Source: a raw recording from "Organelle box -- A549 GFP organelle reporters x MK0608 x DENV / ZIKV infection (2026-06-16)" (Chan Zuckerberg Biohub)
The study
Live human lung adenocarcinoma A549 cells carrying a GFP organelle marker and an mCherry virus reporter are filmed uninfected or infected with dengue or Zika virus, with the viral replication inhibitor MK-0608 or its solvent DMSO.

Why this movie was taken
It is one of 16 fields of well C1, dengue virus plus DMSO (no antiviral); fields may overlap. Other wells with this marker are uninfected or drug-treated. Top left: GFP-SEC61B, endoplasmic reticulum (ER). Top right: label-free phase, one plane. Bottom left: mCherry pAL40, dengue infection sensor; from general knowledge, not the record, such sensors are anchored in the ER and move into the nucleus once the viral protease cuts them. Bottom right: merge, GFP green, mCherry magenta. Spinning-disk confocal; GFP is a maximum projection that may not span the whole cell depth. 0.353 µm per pixel. Four frames, at 0, 6, 12 and 18 h after the first; filming began a few hours after virus was added (exact time and dose not given). Cells can move, divide or detach unseen between frames. Fixed contrast, gamma 0.7; the brightest parts can saturate. No bleaching, drift or focus correction.

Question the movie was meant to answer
Do the sensor's location, the ER marker and the cells change over 18 h with dengue virus and no antiviral, and if so when and in which cells?

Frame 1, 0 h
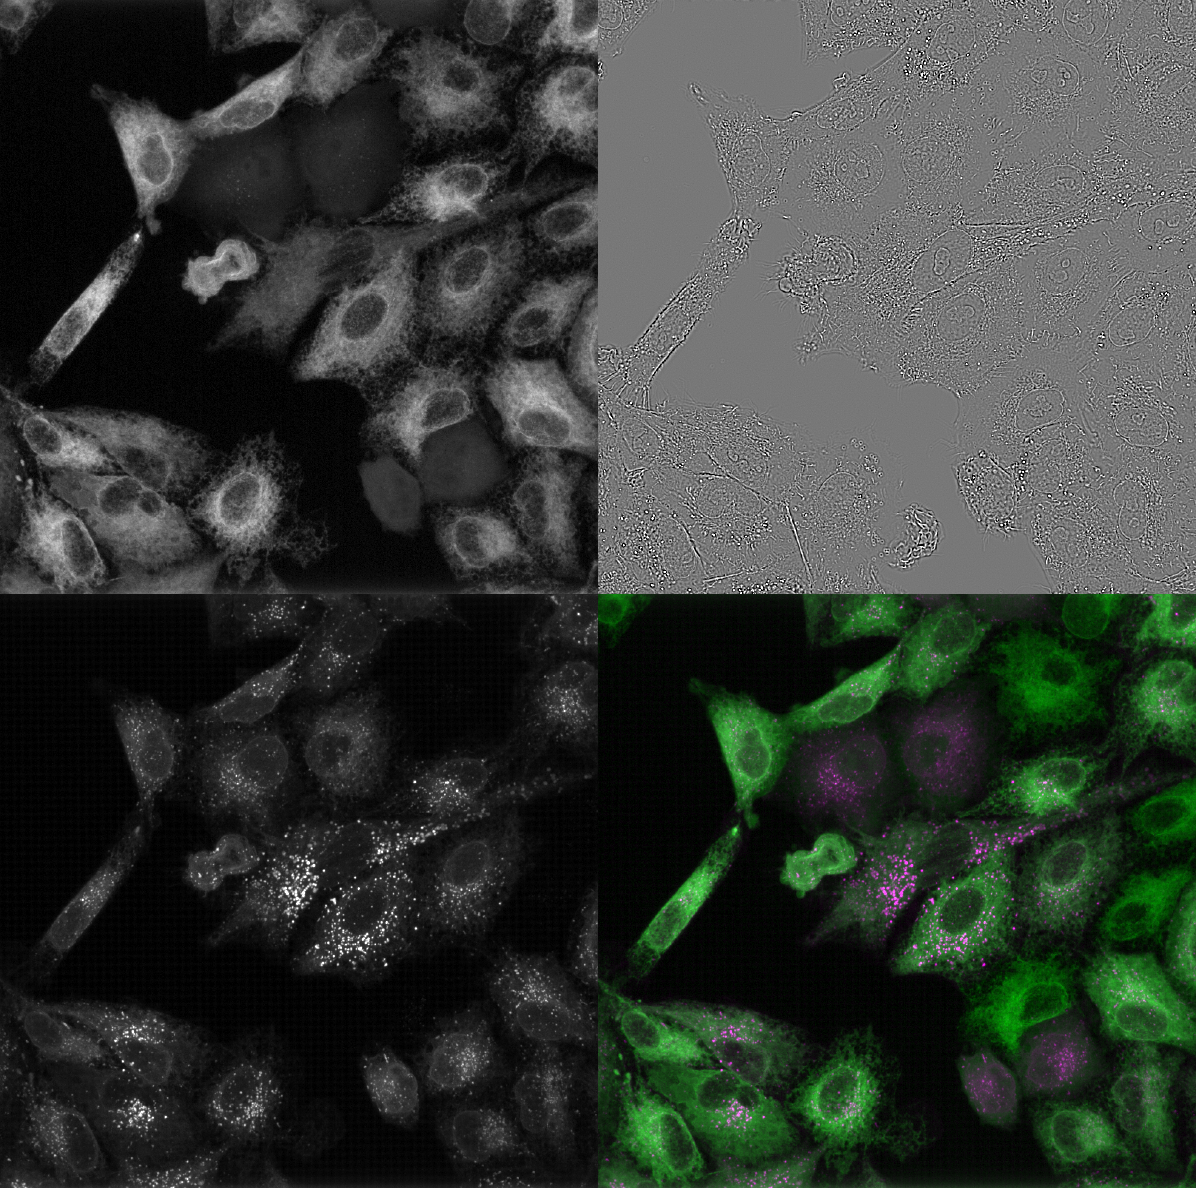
Dengue virus depends on the ER. Its RNA is translated there into one polyprotein threaded through the membrane, which the viral NS2B-NS3 protease and host enzymes cut apart, and in other work replication then remodels ER membrane into vesicles around viral RNA. SEC61B, a subunit of the translocon, reports that membrane, while the pAL40 sensor should stay ER-anchored until the protease frees its mCherry to enter the nucleus. With only DMSO present, nothing blocks the viral polymerase, so the movie asks which cells accumulate protease, and when the ER and cell health follow.

At this point the cells show no clear sign of protease activity. The sensor outlines nuclei and faintly fills the cytoplasm, but no nucleus stands out as filled. Its bright puncta, densest in two neighbouring central cells, are probably mCherry in lysosomes or sensor aggregates, rather than a sign of infection. The ER looks ordinary in most cells, with a continuous nuclear envelope, dense perinuclear membrane and a lacy periphery.

Expression is mosaic: several cells carry sensor with little SEC61B, and a few SEC61B-bright cells carry almost no sensor, so they cannot report infection. Most cells are spread; one compact, two-lobed cell at the gap could be dividing, retracting or dying. Early infection below the sensor's detection remains possible.

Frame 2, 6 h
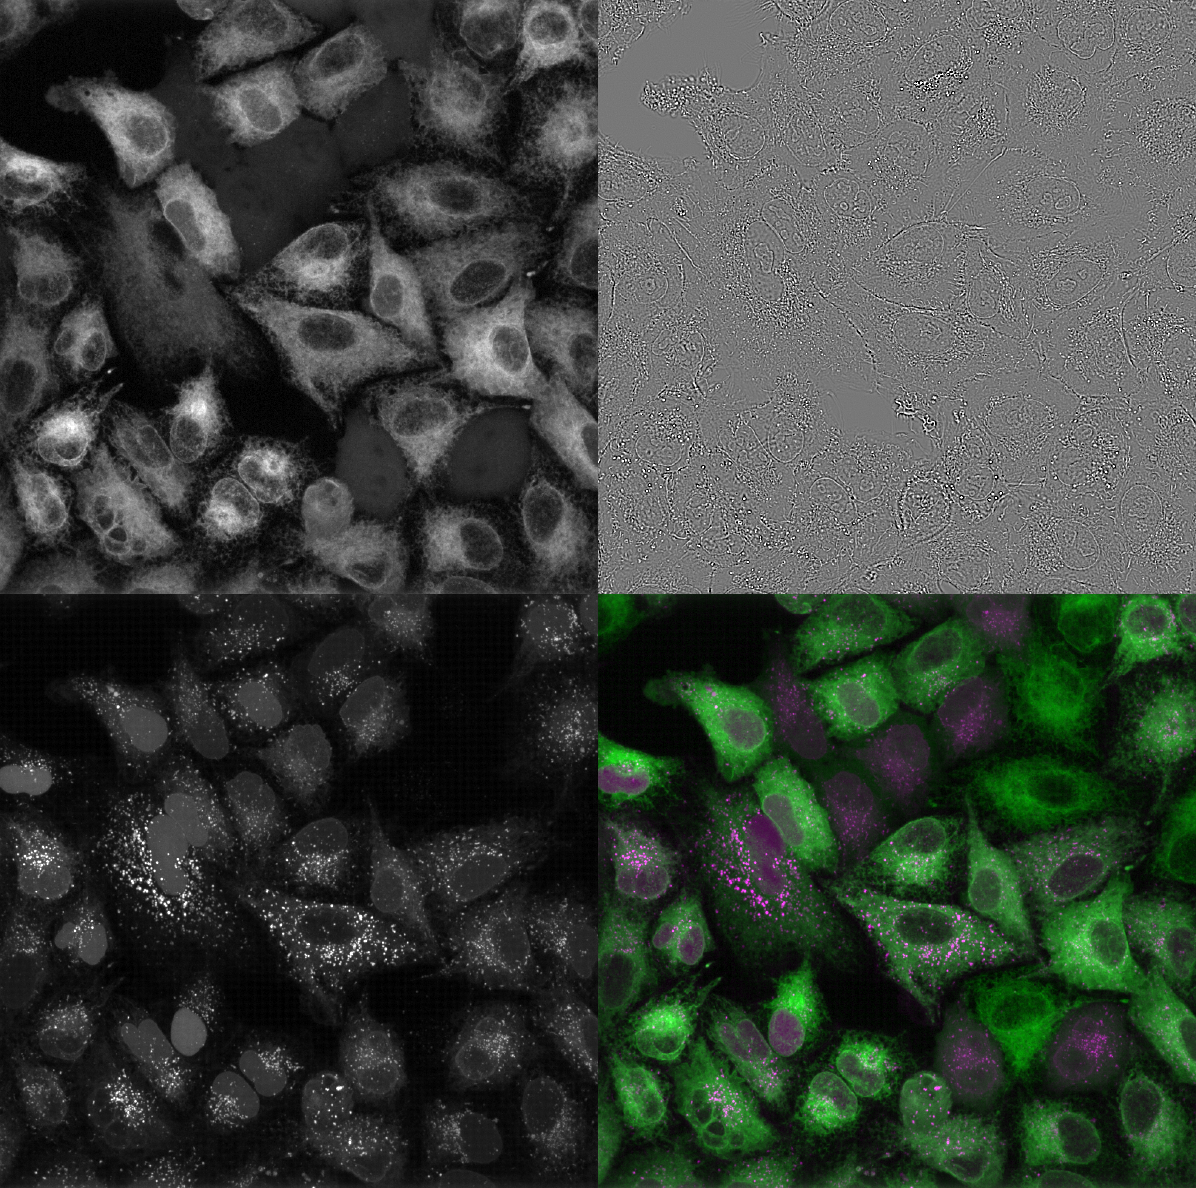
Dengue protease has probably become active in a subset of cells: released mCherry now fills nuclei that the sensor only outlined at 0 h. Uninfected fields filmed at the same time show no such filling. Filling is strongest in a cell at the left edge and in small cells at lower left, slightly ahead of the large, SEC61B-dim cell spread across the former gap and its SEC61B-bright neighbours; others show weaker filling. Since cleavage requires translated viral polyprotein, this uneven response fits different entry times or replication rates, though sensor level also affects brightness.

The puncta do not predict cleavage: the large gap cell is heavily punctate and has responded, while the heavily punctate central cell keeps a dark nucleus. Some responding cells gather SEC61B into a dense patch beside the nucleus, but one of the densest patches sits in a lower-left cell whose nucleus is not filled, and uninfected fields also contain a few cells this dense. Virus-driven ER remodelling is therefore possible but not yet established; compact cell shape could also crowd the ER.

Cells have spread or migrated into the gap, and two abutting small cells may be recent daughters. Several nuclei are notched, lobed or paired, some filled and some not. The most multilobed, at lower left, lacks clear filling, and an irregular nucleus was present there at 0 h; uninfected cells show such shapes too, so they need not be viral damage. Widespread death is not evident.

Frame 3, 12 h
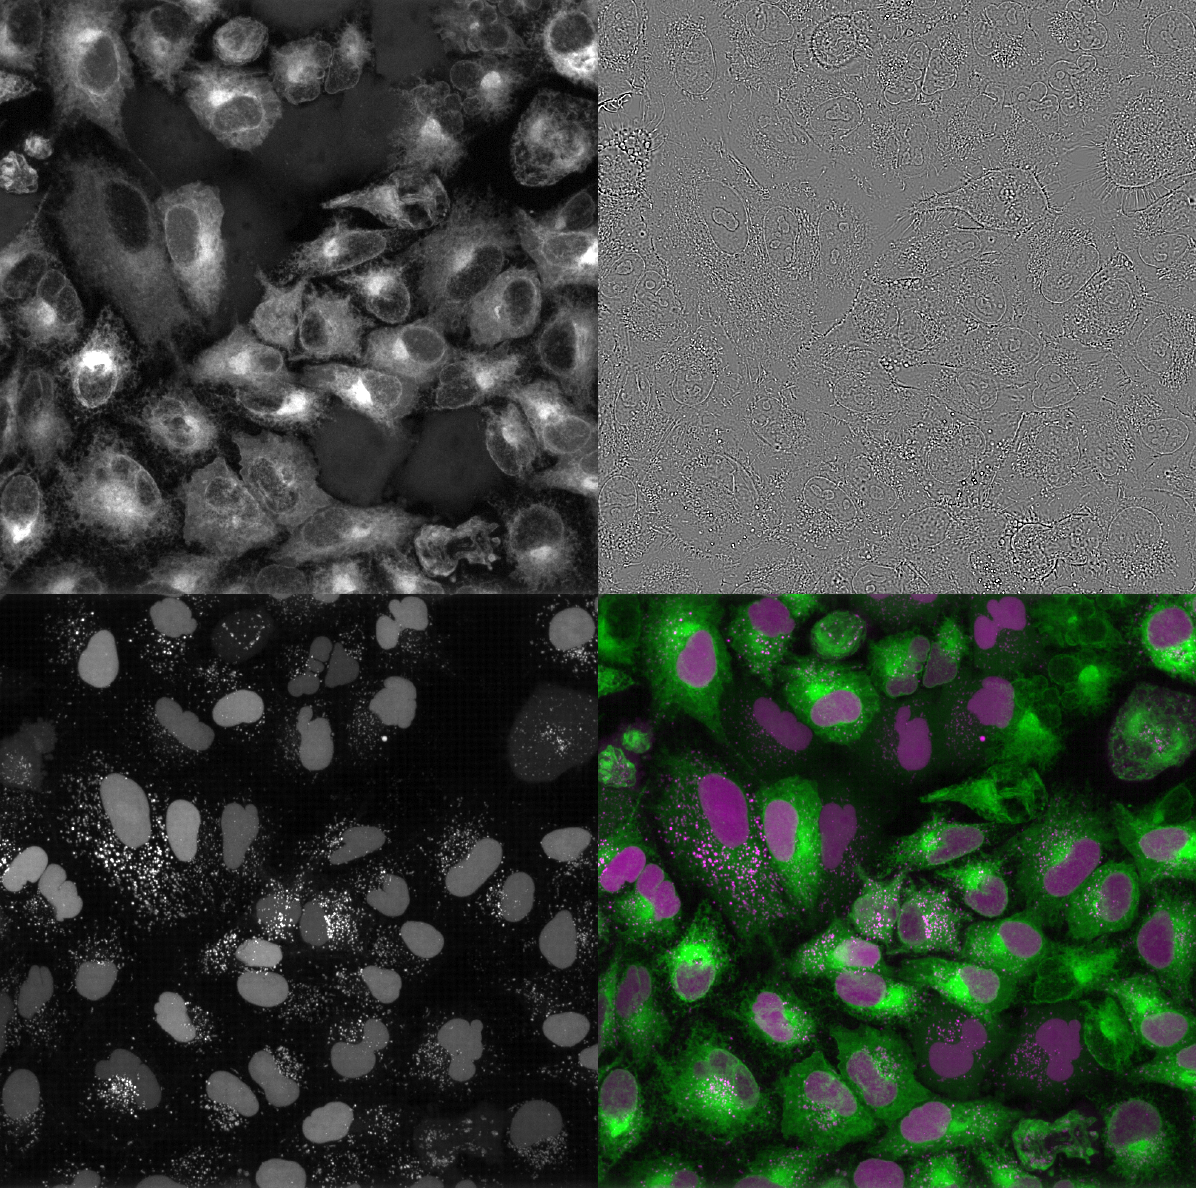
Dengue protease activity has spread from a subset to nearly every cell with readable sensor: released mCherry fills their nuclei while the diffuse cytoplasmic signal fades, as expected if an ER-held pool is being cut. Uninfected fields still show only outlined nuclei. With the polymerase uninhibited, these are probably mostly first-round infections reaching detection at different times. Two puncta-rich central cells, perhaps daughters of the heavily punctate cell, lag: their nuclei are only partly filled, they retain more cytoplasmic sensor than their neighbours, and their ER has no dense patch. Some nuclei elsewhere are dimmer still but lie in cells already cleared of cytoplasmic signal, so they probably just express less sensor.

The ER has reorganised too. Many cells now concentrate SEC61B in a dense patch beside the nucleus, including spread cells and some with almost no sensor. About 20 such patches stand out, against two to six in uninfected fields at this time, which strengthens virus-driven remodelling over crowding or a sensor artefact, although infection in sensor-poor cells is only inferred. Two spread cells near the bottom have filled nuclei but little patch, so sensor release can precede the ER change. Many nuclei are kidney-shaped or lobed, perhaps indented by the juxtanuclear mass, although notched and lobed nuclei also occur in uninfected cells.

A large rounded cell at upper right, anchored by retraction fibres, and a smaller one near the top have mCherry throughout and no distinct nucleus. They are probably in mitosis, when the nuclear envelope opens and freed sensor can spread through the cell, though early death is possible. A dumbbell-shaped cell near the bottom with crumpled, blebbing ER and a blebbing cell at the left edge look in more trouble. Most cells remain attached.

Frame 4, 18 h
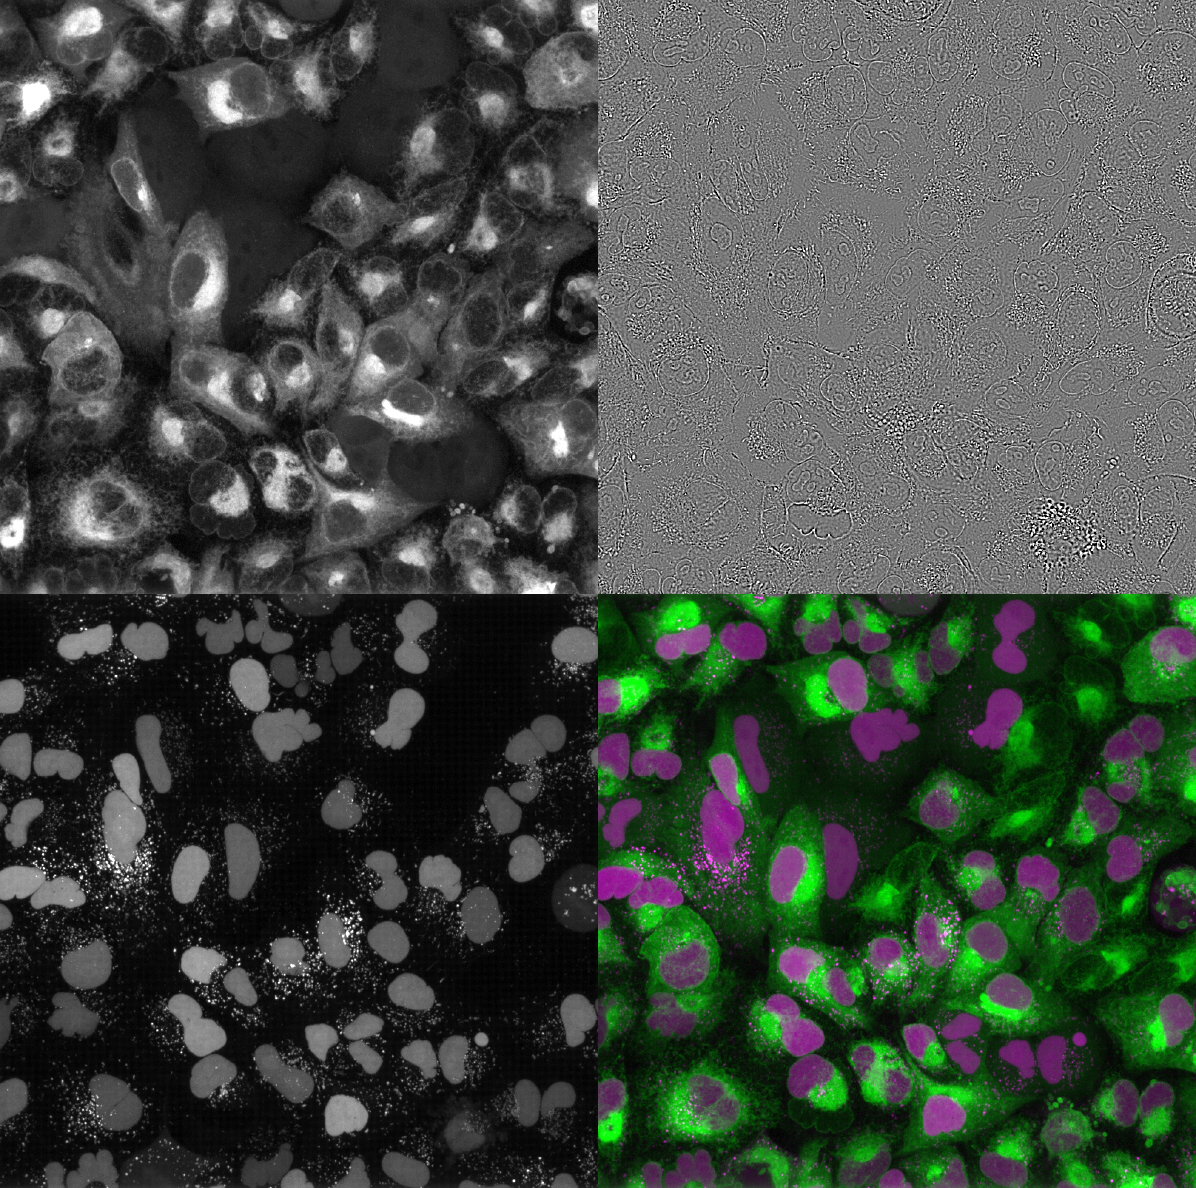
The protease reporter has nearly run its course, while the ER change keeps building. Nearly every cell with readable sensor has a filled nucleus, including the two puncta-rich central cells that lagged, so those were late rather than resistant. A dense ER patch now sits beside at least one nucleus of this pair, which had none at 12 h, so the ER change was late there as well. Further viral replication could no longer be read well from location alone.

The ER keeps condensing: SEC61B forms denser, sharper-edged juxtanuclear masses in most SEC61B-positive cells, with a thinner lacy periphery. The densest membrane covers about 3% of the SEC61B-positive area, roughly twice its share at 12 h, and less than 1% in uninfected fields at the same time. In other work flaviviruses, dengue included, gather ER into such perinuclear replication compartments (PMC10754076), so a viral origin is likely, although no viral RNA or protein is marked here.

Many nuclei curve around these masses or are split into lobes. That fits indentation by remodelled ER, but failed division could also produce separate nuclear bodies. SEC61B-dim cells have lobed nuclei too, so marker overexpression is not required, and uninfected cells also include notched, lobed and paired nuclei. Lobing alone is therefore not a mark of dengue; the close fit of nuclei around dense ER is more telling.

Cell damage remains limited. A rounded, blebbing cell with diffuse mCherry near the bottom is probably the crumpled one from 12 h, and a rounded, vacuolated cell at the right edge is probably dying. Most cells stay attached, so the clearest order across the field is sensor release first, widespread ER condensation next, and overt death in only a few.

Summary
Dengue virus makes its polyprotein at the ER, and the viral protease both helps cut that polyprotein and, as generally understood, releases the sensor's mCherry into the nucleus. At 0 h, the sensor outlined nuclei and filled none clearly, and most cells had lacy ER with a dense perinuclear zone. By 6 h, a subset of cells had mCherry-filled nuclei, strongly in some and weakly in others. By 12 h, nearly every cell with readable sensor had responded, and SEC61B had gathered beside many nuclei. By 18 h, the lagging puncta-rich central cells had filled too, a dense ER patch had appeared in at least one of them, and ER masses across the field were denser and sharper-edged. Three uninfected fields showed neither filled nuclei nor a rise in dense ER over the same 18 h. Dengue and other flaviviruses gather ER into perinuclear replication compartments in other work (PMC10754076), which probably explains the masses, though the movie does not show viral RNA or protein. Cells closed the gap by spreading, migration or division, and only a few blebbed or looked to be dying. In this field, most cells outlasted the first 18 h of filming despite heavily altered ER.

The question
The movie, read with its controls, answers this largely. Sensor location clearly changes: release is first visible at 6 h in a subset, strongest in cells at the left edge and lower left and then in the large SEC61B-dim cell of the former gap and its neighbours. It is nearly universal among readable cells at 12 h and includes the late central pair at 18 h. Dense ER patches at 6 h are no commoner than in uninfected cells, and one lies in a cell without a filled nucleus; they become widespread at 12 h and cover about twice the area by 18 h. In the one MK-0608-treated dengue field examined, only a few nuclei had clearly filled by 12 h, most readable ones had by 18 h, and dense ER stayed rare. The drug therefore appears to delay release, and large ER masses follow or need more viral replication than release does. Nuclear distortion is less specific: lobed or paired nuclei were present at 0 h and also occur in uninfected cells. Death stays limited. Six-hour gaps blur the order within individual cells, and each control condition is a single well.

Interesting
1. Nuclei become curved, lobed or fragmented, even in SEC61B-dim cells. Lobed nuclei also appear in uninfected fields and in the MK-0608 field where dense ER is rare, so ER masses cannot be the only cause; cytoskeletal pulling or failed division could contribute. Whether dengue makes lobing commoner was not counted. Filming every 10 minutes with DNA and lamin markers, in infected and uninfected cells, would separate these.

2. SEC61B forms sharp-edged juxtanuclear masses, also in cells with little sensor. They could be virus-induced membrane, or membrane and misfolded protein gathered at the microtubule-organising centre, as reported for Zika and West Nile virus in A549 cells (PMC13288479). Their rarity in uninfected cells with the same marker argues against marker-driven stacking alone. Staining for double-stranded RNA and NS3, electron microscopy, and an endogenous ER marker would help.

3. The most punctate central cell kept a dark nucleus at 6 h, and its likely daughters filled late, yet the equally punctate large cell responded early. Their ER also lacked a dense patch at 12 h, which favours a later or slower infection over sensor simply being hidden in puncta. Confidence is low, with so few cells and uncertain lineage. Lysosome labelling and single-cell NS3 staining could distinguish these.

